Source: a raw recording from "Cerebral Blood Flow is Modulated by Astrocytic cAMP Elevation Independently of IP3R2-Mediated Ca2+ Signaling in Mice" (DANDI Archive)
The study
The authors ask whether a rise in cAMP in mouse cortical astrocytes changes vessel diameter, and whether that needs calcium release through the IP3 receptor type 2. Astrocytes express, by AAV, bPAC, a bacterial enzyme that makes cAMP under blue light.

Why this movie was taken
It is one of many recordings, not chosen for what it shows, from a collection imaging astrocyte cAMP, astrocyte calcium or blood plasma. Here a 10-week-old female C57BL/6j mouse under ketamine-xylazine is filmed with a one-photon macroscope over somatosensory cortex, from above. Left: fluorescence of a red astrocytic calcium indicator (brighter when calcium rises); vessels are dark, single cells unresolved. Right: smoothed change from the first 14 s (mid-grey none, white brighter, black dimmer), spanning ±98.2%, so modest changes look faint. A 1 s blue pulse is expected at about 14 s, but its time is not stored or clearly visible here. The clip runs 0 to 89.4 s in 150 frames, each averaging 3 raw frames (5 per s), excerpted from a longer recording. No motion or bleaching correction; blood volume, movement and bleaching also change brightness. Scale not recorded; the view may be rotated or mirrored.

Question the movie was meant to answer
Does the astrocyte calcium signal change around the blue-light pulse, and if so when, where and in which direction?

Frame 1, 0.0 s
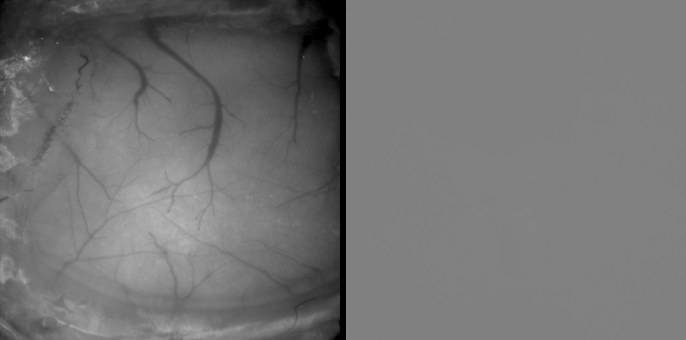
Astrocytes fill this patch of somatosensory cortex, their fine processes reaching synapses and their endfeet wrapping the vessels, so they are placed to couple neural activity to blood supply. Their calcium signals are known to rely largely on IP3 receptor type 2, which releases calcium from the endoplasmic reticulum, often after noradrenaline or other Gq-coupled transmitters act on them. The experiment bypasses those receptors: blue light will switch on bPAC, which makes cAMP inside the astrocytes, and the calcium indicator will report whether that second messenger engages the calcium stores.

Right now the astrocytes appear to be at rest under ketamine-xylazine, which is known to dampen astrocyte calcium activity. The indicator glows diffusely across the tissue, pooled from many unresolved cells, and the change map is almost uniformly at baseline. The brighter central-lower cortex probably reflects stronger viral expression or illumination rather than higher calcium. Surface vessels stand out dark because they carry no indicator and haemoglobin absorbs light; the thick, tapering trunks are probably veins draining toward the window edge, and some of the slender, long-running branches may be arteries. Because blood absorbs this light, any dilation or constriction could itself alter the signal, especially along vessels.

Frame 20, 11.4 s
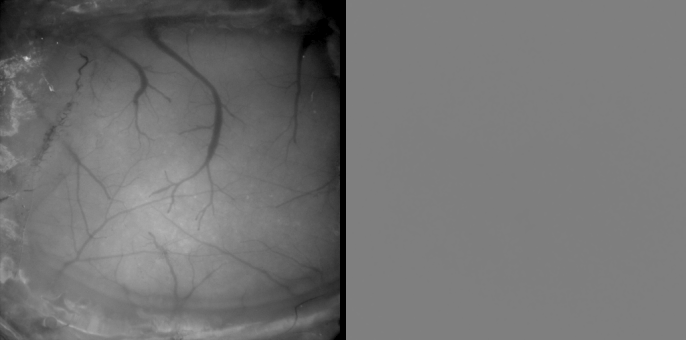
The astrocytes stay at rest through these 11 seconds, before the expected blue pulse: no wave, patch or shared surge of calcium crosses the cortex. The indicator signal sags only very slightly and evenly, by about 1%, which is more like bleaching than a calcium fall. The surface vessels keep the same position and calibre, the larger trunks holding their width to about 1%, so neither movement nor a visible shift in blood volume is disturbing the signal.

The cells are probably not silent. In other work, anaesthetised astrocytes still show small, brief calcium events in their fine processes, but such events are unsynchronised and would average out here, where many cells blur together. What the quiet does rule out is a large, shared calcium surge, such as a burst of noradrenaline can trigger in awake mice. That nearly steady background should make any widespread response after the pulse easier to recognise, though a slow sag must be remembered when judging a late return to baseline.

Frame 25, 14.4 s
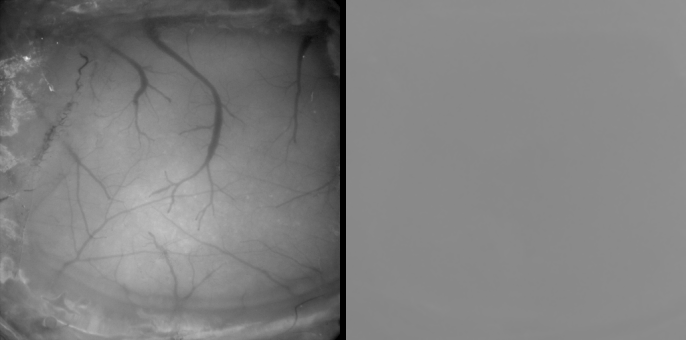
The astrocytes were still at rest through 13.8 s, the faint sag having reached only 1-2%, and the abrupt brightening at 14.4 s is very probably the blue pulse arriving rather than the cells releasing calcium. Within 0.6 s the signal steps up by roughly 7-10% nearly everywhere at once, over parenchyma, over vessels and out to the window margin, slightly more toward some edges. Calcium release should be strongest where astrocytes express the indicator. Other recordings from this mouse show a step of the same size and shape when their pulse, timed at 14.2-15.2 s, leaks into the camera. Red indicators of the R-GECO family also brighten under blue light independently of calcium (PMC3586699), so a small direct effect on the indicator may be mixed in.

If this is the pulse, bPAC is now starting to convert ATP to cAMP inside the astrocytes. In neurons, a brief flash makes bPAC-driven cAMP signals peak within about 1-2 s (PMC8522238), so any calcium response should develop after the flash begins and outlast it. The vessels show no visible calibre change or shift yet.

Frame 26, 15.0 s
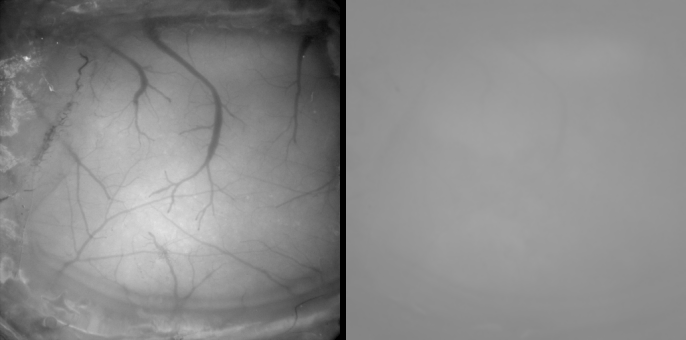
The astrocytes' indicator signal climbs further and now takes on a tissue pattern, so calcium is probably starting to rise on top of the light of the pulse. The gain over baseline has grown to roughly 18-26% over much of the cortex, while the margin stays near 8-12%, little above the even step before it. The gain is largest in the cortex around the smaller vein's tips and in the lower centre. A patch near the window edge, between the two large veins, stands out against its dim surroundings but is slightly weaker, at about 18-22%. Stray light cannot explain this pattern by itself, because it brightened rim and tissue alike.

Timing still urges caution: if the pulse began near 14.4 s, the light may still be on for part of this moment. Blue-light brightening of the indicator itself would also follow where astrocytes express it, and uneven illumination could shape the pattern. If calcium is rising, the bPAC-made cAMP would have engaged it within about a second. Vessel calibre looks unchanged, so dilation or constriction is not a likely cause.

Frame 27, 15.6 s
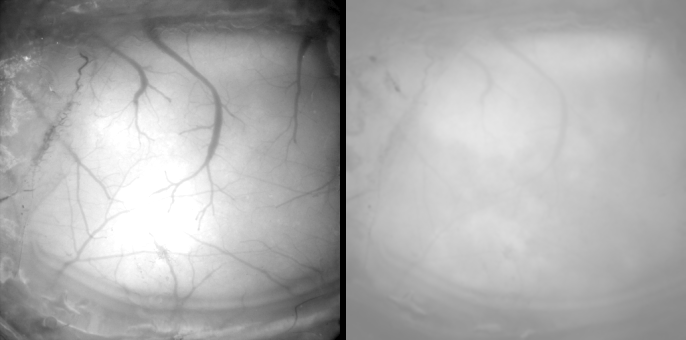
The astrocytes are now very probably raising their calcium together across most of the exposed cortex. In 0.6 s their indicator signal jumps from roughly 20% above baseline to about 40-75%, a much larger gain than either earlier step. The rise is strongest in cortex around the tips of the smaller vein, followed by the tissue below it and the edge patch between the two large veins. It is weaker over the large vein and at the rim, where scattered glow from tissue may explain the gain. Stray light should have levelled off or ended with the pulse, so the acceleration favours calcium, although blue-light brightening of the indicator could still contribute.

The near-simultaneous onset suggests that many cells were triggered at once, rather than a wave passing between neighbours. cAMP is known to sensitise IP3 receptors, and PKA potentiates release through IP3R2 (PMC5471599), so bPAC could promote store release if some IP3 is already present. This movie cannot separate that from IP3R2-independent calcium entry or light-evoked noradrenaline. In mice without light-sensitive proteins, trains of blue light did not raise astrocyte calcium (PMC5290324), which makes light alone a less likely trigger. Resolvable vessels show no clear calibre change.

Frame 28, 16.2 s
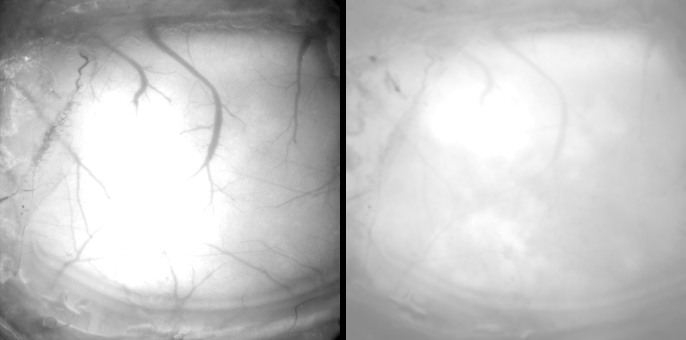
The astrocytes' calcium is still climbing across the exposed cortex, and the tissue around the tips of the smaller vein remains the strongest responder, as it was at 15.6 s. That patch now reaches the top of the change scale, at least about 98% above baseline, while the remaining cortex ranges from roughly 55% on the far side of the large vein to 90% nearby. If the 1 s pulse began near 14.4 s, it should be over by now, so the continuing rise weakens direct light effects. Purified R-GECO1 loses its blue-light brightening with a time constant of about 0.6-1 s (PMC3586699), though the indicator used here may differ and the pulse time remains unconfirmed.

Cortex near and far brightens almost in step, with half the rise reached within a few tenths of a second everywhere. This looks like local differences in gain, perhaps from bPAC or indicator expression or light dose, rather than a wave travelling between cells. In the raw view the glow now exceeds the display range and hides fine vessels, which is not constriction; those still visible keep their calibre. The change map is limited only where it reaches the top of its scale.

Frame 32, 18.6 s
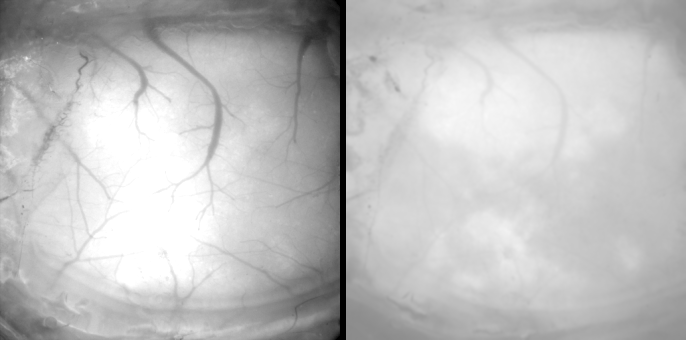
The astrocytes' calcium has peaked and is now falling across the exposed cortex, so this is a transient rather than a lasting step. Most cortex peaks at about 16.8 s, some 2.4 s after the first brightening, and the periphery and rim at about 17.4 s, a lag of one frame. The cortex around the smaller vein's tips stays at or near the top of the scale until about 18 s. By 18.6 s that patch is roughly 85-90% above baseline and much of the rest about 50-75%. A rise that continues for more than a second after the presumed 1 s pulse, followed by a fall lasting seconds, strengthens the case for calcium, although slow recovery of a light-affected indicator could contribute.

In neurons given a brief flash, bPAC-driven cAMP signals took about 10 s to fall by half (PMC8522238), so cAMP is probably still elevated here. The fall may then reflect closing release channels, partly emptied stores and calcium pumping by SERCA and the plasma membrane. Fine vessels reappear as the raw glow returns to display range, which is not evidence of dilation; visible trunks show no clear calibre change.

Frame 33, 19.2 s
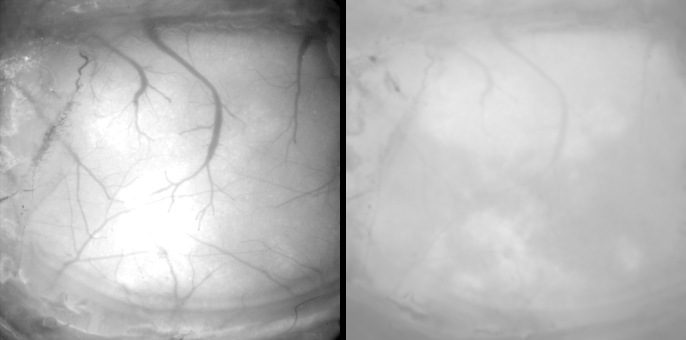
The astrocytes are still clearing calcium, and the decline is shared across the exposed cortex rather than retreating from one side. In 0.6 s the patch around the smaller vein's tips drops from roughly 86% to 76% above baseline, while the less responsive tissue below it loses fewer points, to about 55-60%. Both lose about an eighth of their gain, so they appear to differ more in response size than in clearance rate. The patch keeps its border as it dims, which fits fixed differences in expression or light dose better than a wave moving between cells.

The lower-centre astrocytes and a small patch to their side fade a little more slowly, each keeping a slightly larger lead over their immediate surroundings than at the peak. Their release may be ending later, or their pumps may be slower. Elsewhere, pumping by SERCA and the plasma membrane probably now exceeds release, although the indicator's own unbinding may slow the visible fall. The larger vessels show no clear calibre change, so added blood absorption is not an obvious cause of the dimming.

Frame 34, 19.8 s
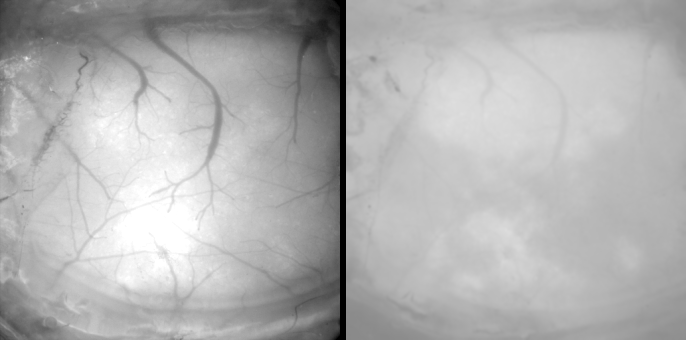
The astrocytes keep clearing calcium, with no second release. The patch around the smaller vein's tips eases to roughly 65-70% above baseline and the less responsive tissue below it to about 49-55%, again losing a little over a tenth of their gain in 0.6 s. At that pace the signal decays with a time constant of about 5 s. Red calcium indicators generally release calcium faster than this: R-GECO1 has a half-decay of about 0.1 s and RCaMP1h about 0.4 s in solution (PMC3586699). The slow fall therefore probably reflects the cells themselves: pumps working against residual release or entry, and neighbouring astrocytes finishing at slightly different times. That pace alone cannot show whether IP3R2 stores supplied the calcium.

Tissue returning to display range in the raw view reveals small bright spots near the vein tips and a fine vessel crossing the lower centre. The spots may be clumps of strongly expressing astrocytes, not new activity. The visible trunks still show no clear calibre change, so a vascular response, if any, is not evident 3 s after the calcium peak.

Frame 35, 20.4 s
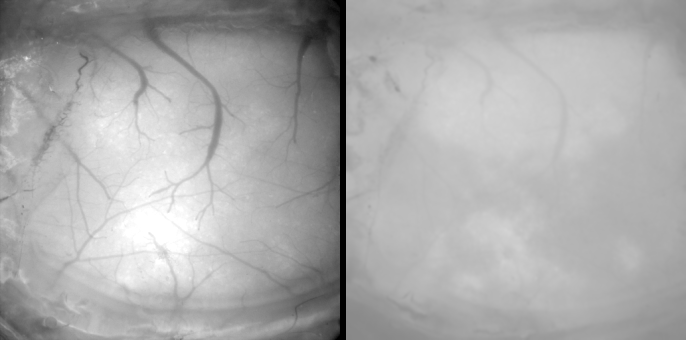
The astrocytes are still clearing calcium, about 3.6 s after the peak, and the fall has become slightly gentler in absolute terms. The tissue around the smaller vein's tips slips to roughly 60% above baseline and the less responsive cortex below it to about 45-50%. A loss that shrinks with the remaining signal is what pumps acting on a falling calcium level would produce, though two frames cannot establish the curve.

Mottled patches in the lower centre, and a small one to their side, stay above their surroundings without spreading. At the peak they exceeded their neighbours by roughly 8-15%, and the smaller patches now exceed them by about 15-20%. These astrocytes therefore both responded a little more strongly and are clearing a little more slowly, perhaps because release ends later or removal is weaker there. The fixed borders still argue against a wave.

The large veins remain darker in the change map, as expected of blood carrying no indicator and glowing only with scattered light. Their calibre is not visibly different, but changes of a few percent would be missed.

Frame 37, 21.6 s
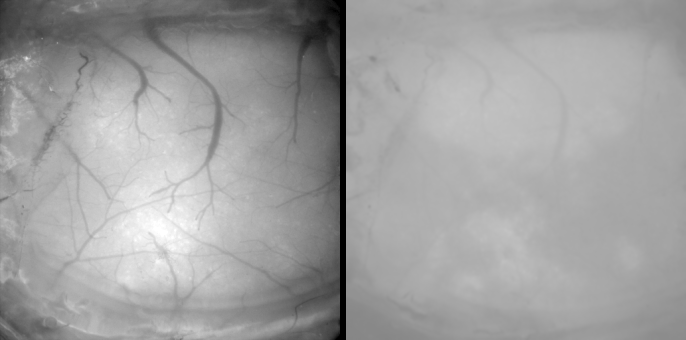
The astrocytes are still clearing calcium across the exposed cortex, steadily and without a second release, now about 4.8 s after the peak. In 1.2 s the patch around the smaller vein's tips falls to roughly 45-50% above baseline and the less responsive cortex below it to about 35-40%. Both have lost close to a fifth of their remaining gain, which supports the proportional, pump-like decline suggested earlier. Most of the cortex is now at or below half its peak. If bPAC-made cAMP is still high, as other work would predict, it is not holding calcium up; the release or entry pathway may have adapted or run down, though cAMP is not measured here.

The mottled lower-centre astrocytes and the small side patch remain above their neighbours in the same places, still by up to about a fifth, so their slightly slower clearance has not yet been made up. Fine vessels continue to emerge with the falling glow, while visible trunks show no clear calibre change, leaving blood volume an unlikely driver of this widespread dimming.

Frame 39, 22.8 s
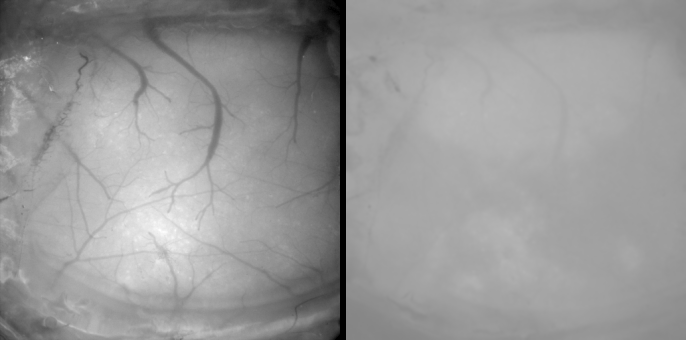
The astrocytes are still clearing calcium, about 6 s after the peak, and the regional differences are shrinking as the shared signal falls. The cortex around the smaller vein's tips eases to roughly 39% above baseline and the less responsive tissue below it to about 28-34%. Each loses a little under a fifth of its remaining gain in 1.2 s, so removal, probably by SERCA and plasma-membrane pumps, continues to outpace release or entry.

The mottled lower-centre astrocytes now stand close to the vein-tip tissue, at about 34-38%, while the small patch to their side remains lower, at about 29%. Compared with their own surroundings, both keep the slightly enlarged lead they gained after the peak, so slightly slower clearance or longer residual release in these cells is plausible, though the difference is small. They fade in place, without spreading.

Visible trunks and branches show no clear calibre change, so any vascular response to the calcium or cAMP remains below what this view resolves.

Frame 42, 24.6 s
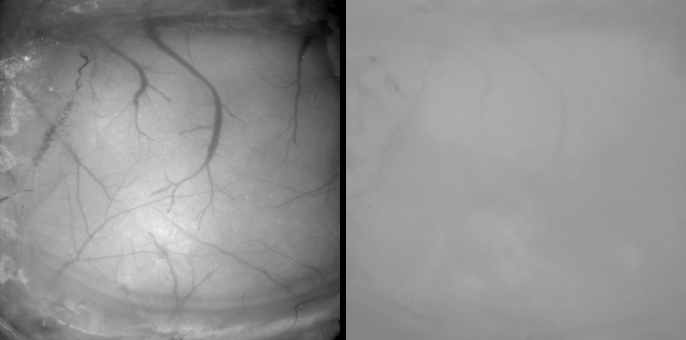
The astrocytes are still clearing calcium, about 7.8 s after the peak, with no second release, but the clearance is now slowing. Over 1.8 s the cortex around the smaller vein's tips falls to roughly 32% above baseline and the less responsive tissue below it to about 22-28%. Each loses about 17-20% of its remaining gain, whereas the earlier pace would have removed over a quarter. Calcium may be settling toward a raised level, or a slower, non-calcium component may be starting to show beneath the transient.

The mottled lower-centre astrocytes and the small patch to their side fade toward their surroundings in absolute terms, the side patch to only about 4 points above. In proportion they keep nearly the same lead as at 21.6 s, so the shrinking contrast mostly reflects the shared fall. This fits a delayed finish or slightly slower clearance in those cells after the peak, rather than new activity.

The vein-tip tissue keeps its border, consistent with fixed differences in expression or light dose. Visible vessels show no clear calibre change.

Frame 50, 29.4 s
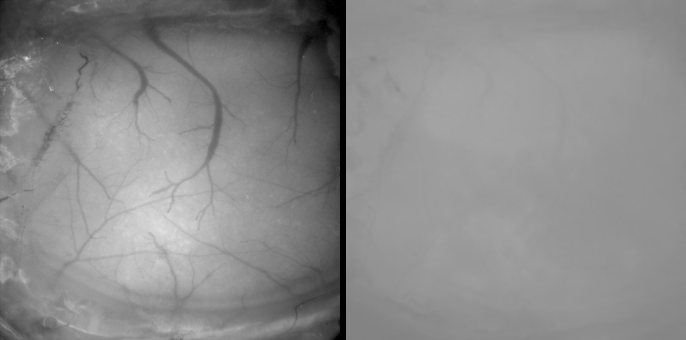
The astrocytes' calcium decline has slowed markedly, so the signal now appears to be approaching a raised level rather than heading straight back to rest. Over 4.8 s the cortex around the smaller vein's tips falls to roughly 26% above baseline and the less responsive tissue below it to about 18-23%. The earlier loss of a fifth every 1.2 s would have brought both well below this, which confirms the slowing noted at 24.6 s.

Slow residual release or entry, perhaps sustained by lingering cAMP, could now partly balance the pumps. The remaining elevation is not clearly calcium, however: the window margin also stays raised by about 9-16%, close to the weaker cortex, so scattered glow, a lasting light effect on the indicator or changed illumination could contribute.

The lower-centre and side patches have given back part of the extra lead over their surroundings gained after the peak, so their astrocytes show no sustained extra release. Visible vessels keep their apparent calibre 12.6 s after the peak.

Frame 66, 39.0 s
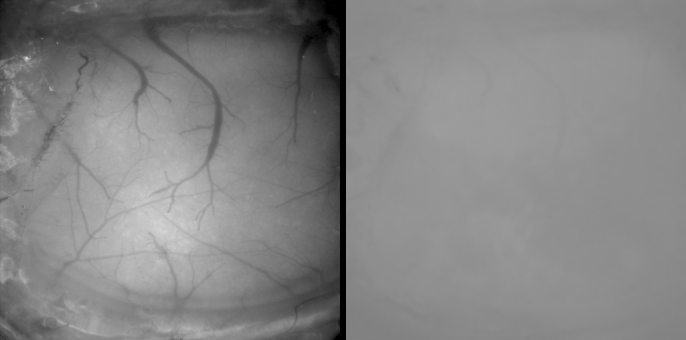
The astrocytes' signal is still creeping back toward rest 22 s after the calcium peak, so the raised level suggested at 29.4 s is a slow tail rather than a fixed plateau. Over 9.6 s the cortex around the smaller vein's tips eases to roughly 21% above baseline and the less responsive tissue below it to about 13-18%. That is only about a fifth to a quarter of the remaining gain, against a fifth every 1.2 s just after the peak, so the decay has a fast and a slow phase. The slide pauses between about 35 and 38 s, with a shared rebound of about one point, too small and diffuse to count as a new release.

Pumps probably removed most of the released calcium in the fast phase. The tail could be weak release or entry fading as bPAC-made cAMP is broken down. The window margin drifts down as well, and a faint sag was present before the pulse, so slow indicator recovery, scattered glow or bleaching may contribute.

The vein-tip tissue stays slightly higher within its old border, and visible vessels show no clear calibre change.

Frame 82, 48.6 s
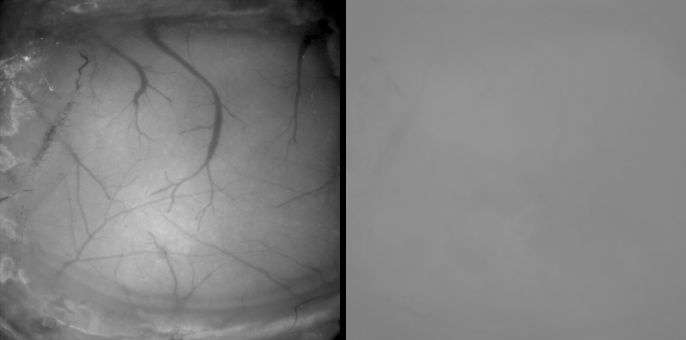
The astrocytes' signal keeps drifting slowly toward rest, now about 32 s after the calcium peak, with no new release. Over 9.6 s the cortex around the smaller vein's tips eases to roughly 15% above baseline and the less responsive tissue below it to about 8-12%. The vein-tip tissue loses about 0.6 points per second, the same as in the previous interval, although less signal remains to lose. A straight slide is less like pumps clearing a falling calcium level, which should slow as it nears rest, and more like a drift added to any calcium tail.

If part of the tail is calcium, pumps are probably working against a weak release or entry that fades as bPAC-made cAMP is degraded. The window margin declines too, and the sag before the pulse, if it continued, would account for about a quarter to a third of the present loss, so bleaching and scattered glow are likely contributors. The vein-tip tissue still stands faintly above its neighbours within its old border, which suggests part of the tail belongs to the original responders. Visible vessels show no clear calibre change.

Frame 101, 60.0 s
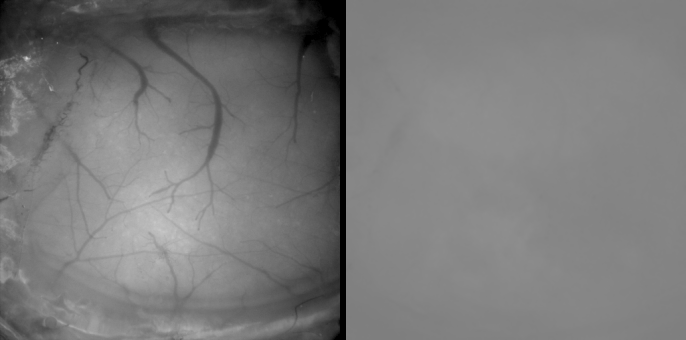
The astrocytes have come close to their resting signal, about 43 s after the calcium peak, and the slow phase has continued without a second release. Over 11.4 s the cortex around the smaller vein's tips eases to roughly 10% above baseline and the less responsive tissue below it to about 5-8%. The slide levels for a few seconds around 48-53 s and then resumes, a change of well under one point. The continued fall argues against a maintained calcium plateau on this timescale.

If the tail is calcium, the weak release or entry behind it is probably running down as cAMP is degraded, letting pumps restore the resting level and SERCA refill the stores. The remaining regional difference is now so small that indicator recovery, bleaching or a slight change in blood volume could account for much of it. The surface vessels hold their position and show no clear calibre change, although a change of a few percent would still be missed.

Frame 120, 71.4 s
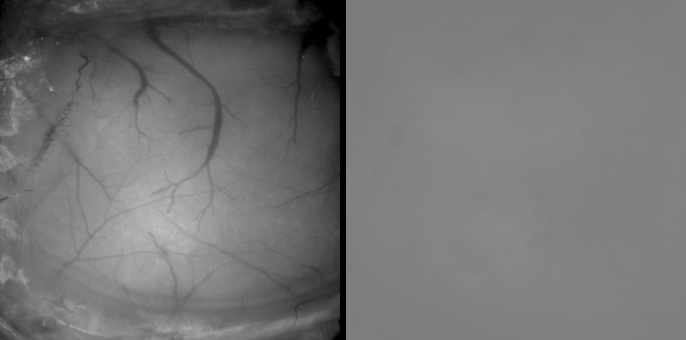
The astrocytes are now nearly indistinguishable from rest, about 55 s after the calcium peak. Over 11.4 s the cortex around the smaller vein's tips slips to roughly 5% above baseline and the less responsive tissue below it to about 2-4%, while the old border between them has almost dissolved. The edge patch between the large veins is already about 1% below its starting level and the rim beside it about 3% below. The slide has been close to a straight line, about 0.3-0.45 points per second in this interval, and no new release interrupts it.

This near-complete recovery suggests that the response left the cells without gross lasting calcium overload. It does not show that cAMP has returned to rest, because calcium release can adapt while cAMP stays raised. Bleaching would also lower the signal, so calcium could still be slightly elevated beneath it. The surface vessels hold their position and show no clear calibre change, so a slow vascular response to cAMP, if present, remains too small to see here.

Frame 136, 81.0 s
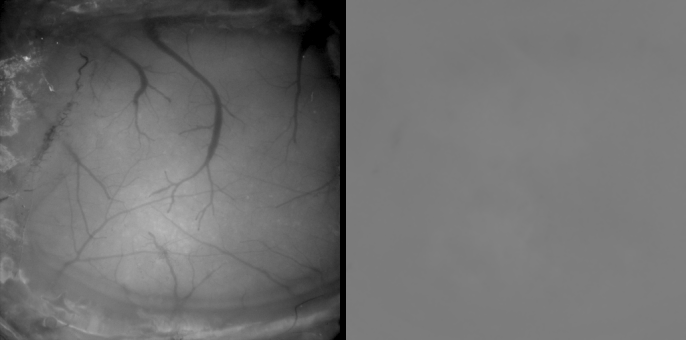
The astrocytes' signal has passed back through its pre-pulse level, at about 76 s for the cortex as a whole and 79 s around the smaller vein's tips, and in places it now lies below. The cortex around those tips and in the lower centre sits within about 1-2% of baseline, while tissue nearer the window edge and beside the smaller vein's trunk, and the margin itself, lie roughly 2-5% under it. The change is gradual, with no new release.

Pumps restoring resting calcium should bring the signal to baseline, not past it at an almost undiminished pace. Because the dip includes the poorly responding margin, and a faint sag was present before the pulse, bleaching is more likely than calcium falling below rest; a small rise in absorbing blood could add to it. This strengthens the earlier caution that part of the slow tail was not calcium, so its pace cannot be read as a clearance rate. A true calcium undershoot, for instance from incompletely refilled stores, remains possible. Surface vessels show no clear calibre change, but small dilation would be missed.

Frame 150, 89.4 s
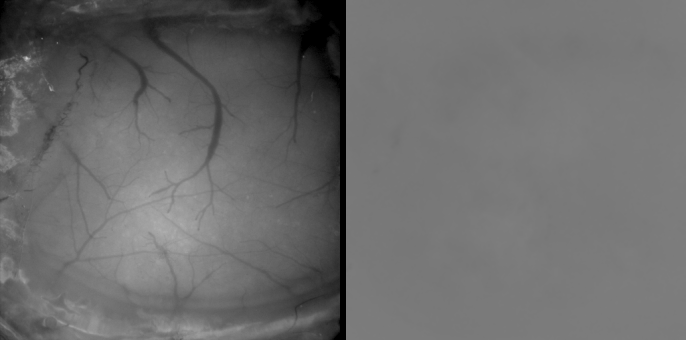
The astrocytes show no new calcium release as the clip ends, about 73 s after the peak, and their signal drifts further below its pre-pulse level. Most cortex now lies roughly 3-6% under baseline, with a deeper, diffuse dip of about 8-10% beside the smaller vein's trunk. Slow bleaching could explain the general drift but would less readily produce a local dip, so slightly more absorbing blood there, or a small calcium undershoot as stores refill, is possible. That tissue had responded strongly, at about 93% above baseline. The visible vessels show no clear calibre change.

Overall, after an even step of light at 14.4 s, the astrocytes raised calcium nearly together from about 15 s and peaked near 16.8 s. The gain halved within about 5 s and lost nearly three quarters within 10 s, then a nearly straight slide returned the signal to baseline by about 80 s. This fits a brief cAMP-triggered response, with some direct light effect possible at onset. Without a bPAC-free or IP3R2-lacking mouse, the movie cannot establish the trigger or calcium source.

